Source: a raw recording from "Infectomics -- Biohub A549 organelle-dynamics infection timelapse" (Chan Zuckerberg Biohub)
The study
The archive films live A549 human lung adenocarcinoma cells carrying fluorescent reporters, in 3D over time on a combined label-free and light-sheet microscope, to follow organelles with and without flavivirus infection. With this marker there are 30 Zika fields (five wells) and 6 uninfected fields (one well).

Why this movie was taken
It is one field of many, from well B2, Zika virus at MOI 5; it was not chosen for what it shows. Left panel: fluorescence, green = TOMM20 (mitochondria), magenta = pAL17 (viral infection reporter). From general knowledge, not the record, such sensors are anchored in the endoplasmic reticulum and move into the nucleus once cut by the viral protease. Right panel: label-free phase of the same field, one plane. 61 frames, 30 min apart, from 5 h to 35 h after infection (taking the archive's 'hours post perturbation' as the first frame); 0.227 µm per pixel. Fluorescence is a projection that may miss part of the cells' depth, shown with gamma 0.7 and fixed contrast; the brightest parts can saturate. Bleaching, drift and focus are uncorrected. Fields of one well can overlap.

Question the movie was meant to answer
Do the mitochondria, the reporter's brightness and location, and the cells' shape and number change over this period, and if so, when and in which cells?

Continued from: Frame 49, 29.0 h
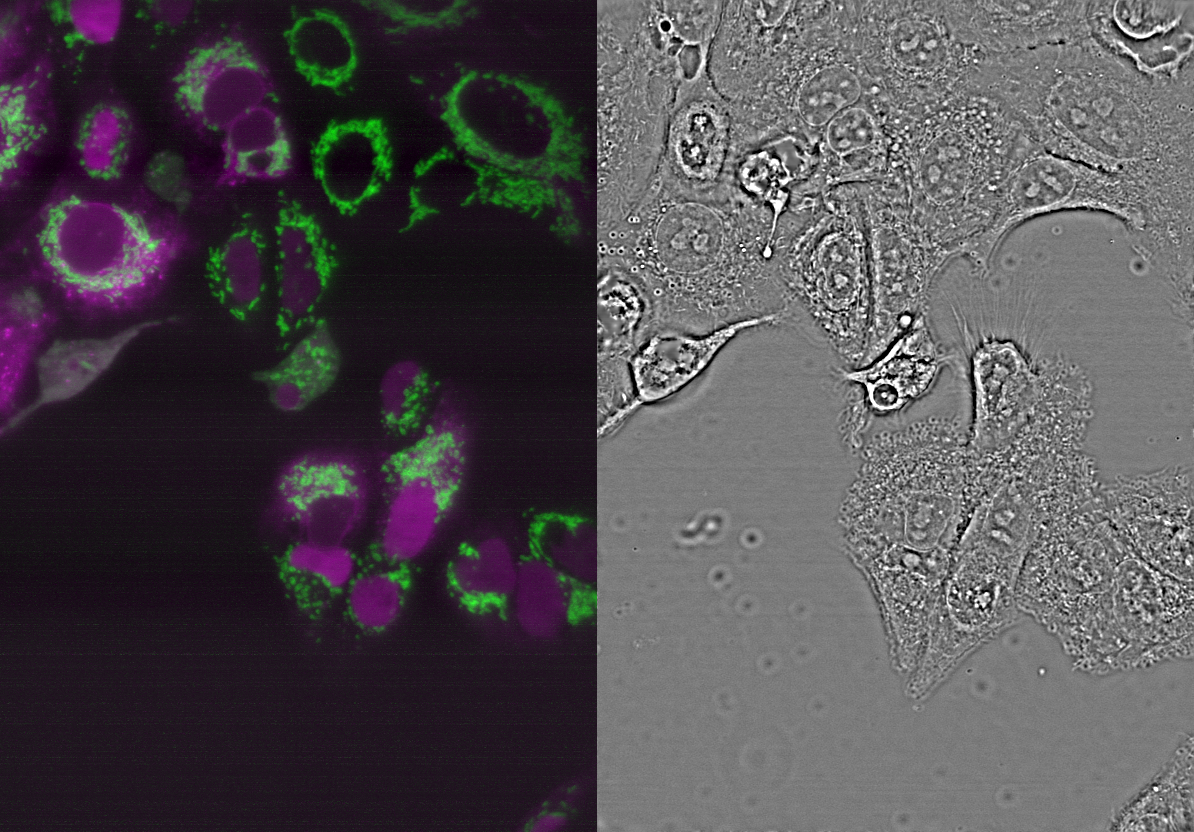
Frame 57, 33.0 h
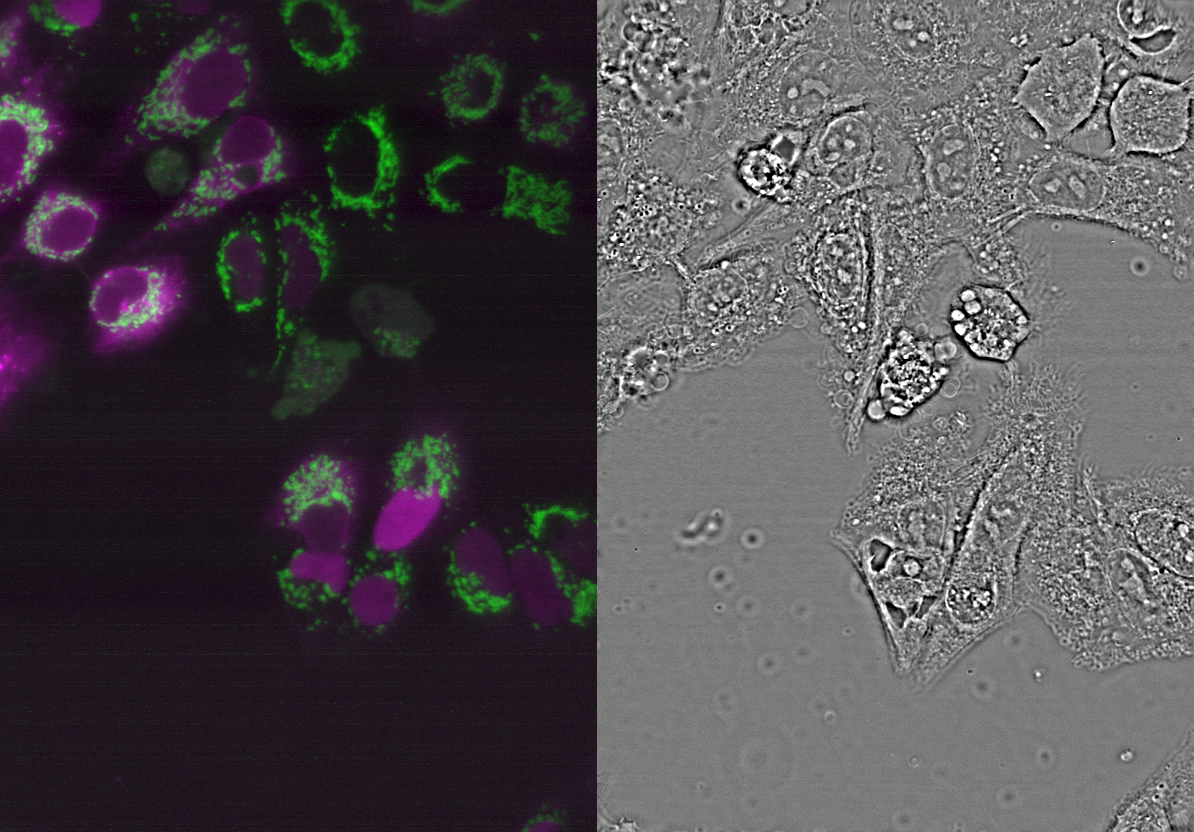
Division and death now run side by side, in different cells: those with reporter-filled nuclei die, and those with membrane-bound or little reporter divide. The retracted survivor in the gap balled up and blebbed by 29.5 h. By 30.5 h it had lost nuclear reporter and shrunk to a vacuolated body with diffuse TOMM20, pulled against the sheet. The remaining cell of the close sheet pair also broke into blebs by 29.5 h, losing its nuclear reporter. Both had held bright nuclei for about 13 to 16 h. An older corpse at the left edge ballooned and then faded, probably through secondary membrane rupture.

Meanwhile the leftmost sheet cell, with its rimmed nucleus and cytoplasmic probe, rounded at 32 h and had divided by 32.5 h. Its daughters have respread with nuclei still dimmer than their cytoplasm, so the reporter they regained reflects post-mitotic import. The large low-reporter cell at the right divided too.

The right central nucleus has brightened further, to about four times the level around its mitochondria, without mitosis, which strengthens the case for cleavage. Every death followed so far came after probe had entered the nucleus, so reporter activation and death look coupled, with a delay of many hours; some activated cells, including the slim sheet daughters, are still alive.

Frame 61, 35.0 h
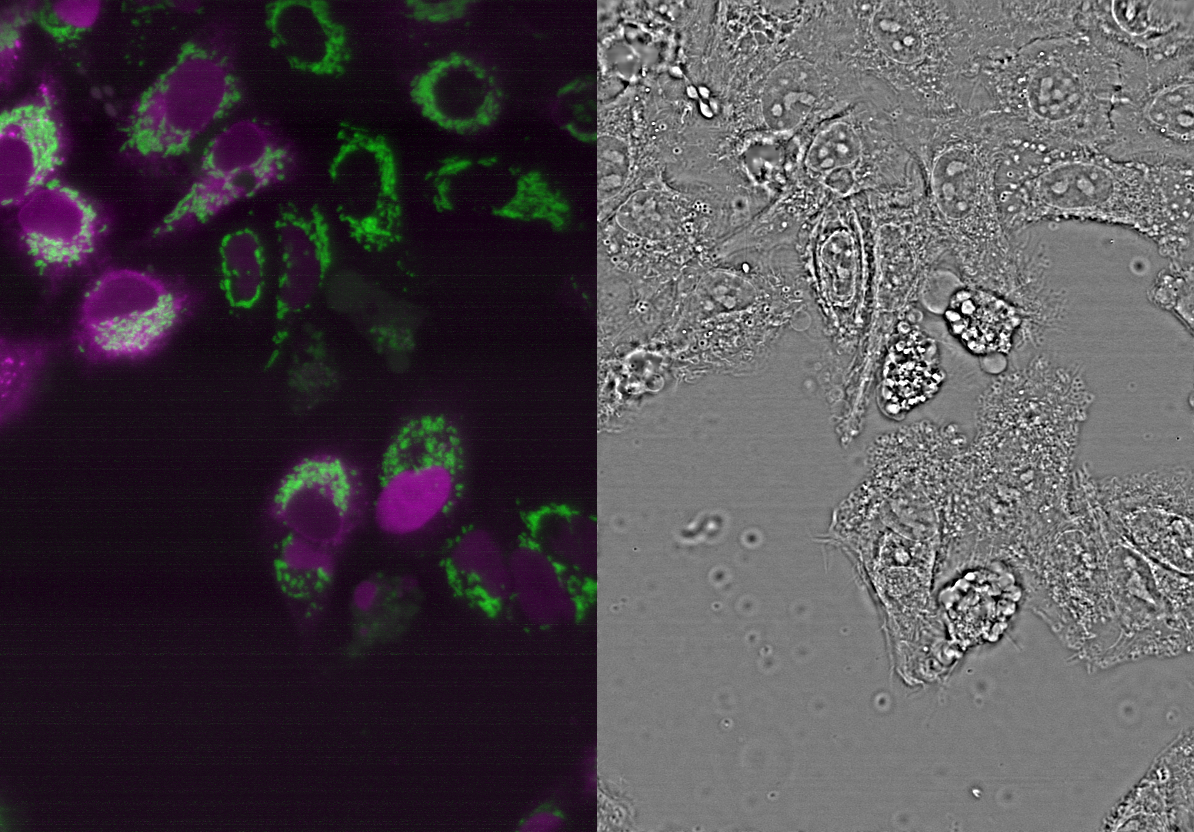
Death continues to the last frame in cells that have activated the reporter. The small bright-nucleus cell at the base of the central group was intact at 33.5 h, but by 34 h it had burst into blebs. It was the first cell to move probe into its nucleus, near 10 h, so it survived about 24 h afterwards. Its mitochondrial pattern became diffuse, and only a compact reporter remnant survived, perhaps condensed nucleus. The speed resembles apoptosis. Older corpses are losing their diffuse TOMM20 signal, one abruptly by 33.5 h and another as it ballooned, which fits secondary membrane rupture.

The right-hand low-reporter daughters have flattened, with clear nucleoli and perinuclear mitochondria, so their division succeeded. Low-reporter neighbours keep threadlike networks.

The right central nucleus now stands almost five times above its cytoplasm although the fold beside it has flattened, which weakens cell thickening as the explanation. Its mitochondria have become short and round since its nucleus filled, so mitochondrial stress follows activation here. Both daughters of the leftmost sheet cell keep rimmed, dim nuclei, with mitochondria gathered to one side in the lower one.

Responses therefore differ between cells through 35 h. Uninfected fields of this experiment show neither the nuclear shift nor a comparable run of deaths, so Zika infection is the likely cause of both, although no viral antigen is seen here.

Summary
Zika's protease should act at the ER, where it frees pAL17 to enter the nucleus, while TOMM20 shows whether mitochondria fuse, fragment or lose their protein. From 5 to 12.5 h the A549 cells mainly cycled: seven divisions broke mitochondria into pieces that daughters inherited and rebuilt, and displaced reporter temporarily. The probe shift began beneath this. The right-hand lower-central cell, which never divided, started near 10 h, and by 16 h ten tracked nuclei had risen from about 0.6–1 times their surrounding cytoplasm to at least 1.4 times, reaching about 3–5 times by 21 h. Three more, right central and both lower-right daughters, followed between about 22.5 and 28 h. The small trio cell, the leftmost sheet cell and its daughters kept dim, rimmed nuclei, the granular cell did so until it divided, and low-reporter cells cannot report. Seven followed cells collapsed between 24 and 34 h. Divisions after 20 h were all in low-reporter or rimmed-nucleus cells. Two uninfected fields keep nuclei dimmer than cytoplasm to 33 h and show no such run of deaths, whereas another infected well shows both.

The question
The movie answers it largely. Early mitochondrial changes were mostly mitotic (5.5–12.5 h). Reporter moved into nuclei mainly between 10 and 16 h, in most reporter-positive cells, with a late group after 22 h; the timing fits a similar A549 sensor, nuclear from 8–9.5 h after infection and not in mock (PMC5850402). Nuclei brightened while cytoplasm emptied, so bleaching, which dims both markers across the field, does not explain it. Mitochondria became short and rounded by 21 h in left central, the uppermost central cell and the close sheet pair, and in right central between 25 and 35 h; rimmed-nucleus and low-reporter cells kept longer elements. Cells rounded temporarily to divide, whereas blebbing collapse from 24 h was permanent. Division added cells and death removed them; movement across the edges prevents a reliable total. Infection is the likely cause of shift and deaths, though no antigen was imaged.

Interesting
1. All seven followed deaths were in cells whose nuclei had filled 11–24 h earlier; no followed rimmed or low-reporter cell died. Fairly high confidence in the association. The same sensor study found more than half of cells dead within 16 h of nuclear entry and few deaths without it (PMC5850402). Several activated cells, including the slim sheet daughters, lived to 35 h. Test with an uncleavable reporter and viral-antigen staining.
2. Short, round mitochondria appeared hours after the reporter shift and before death in four cells, and after it in right central. Fission or swelling may be an intermediate stress step, but the slim daughters stayed longer-stranded. Moderate confidence. Zika fragments mitochondria in neural cells (PMC7785723). Test with 3D shape measurement, membrane-potential dye and Drp1 inhibition.
3. Corpses became beaded or vacuolated, and some ballooned before losing diffuse TOMM20. This could be apoptosis followed by secondary rupture, or a vacuolating death as reported for Zika in other cells (reviewed in PMC9555206). Low confidence about the pathway. Test with caspase reporter, membrane-impermeant dye and caspase or necroptosis inhibitors.

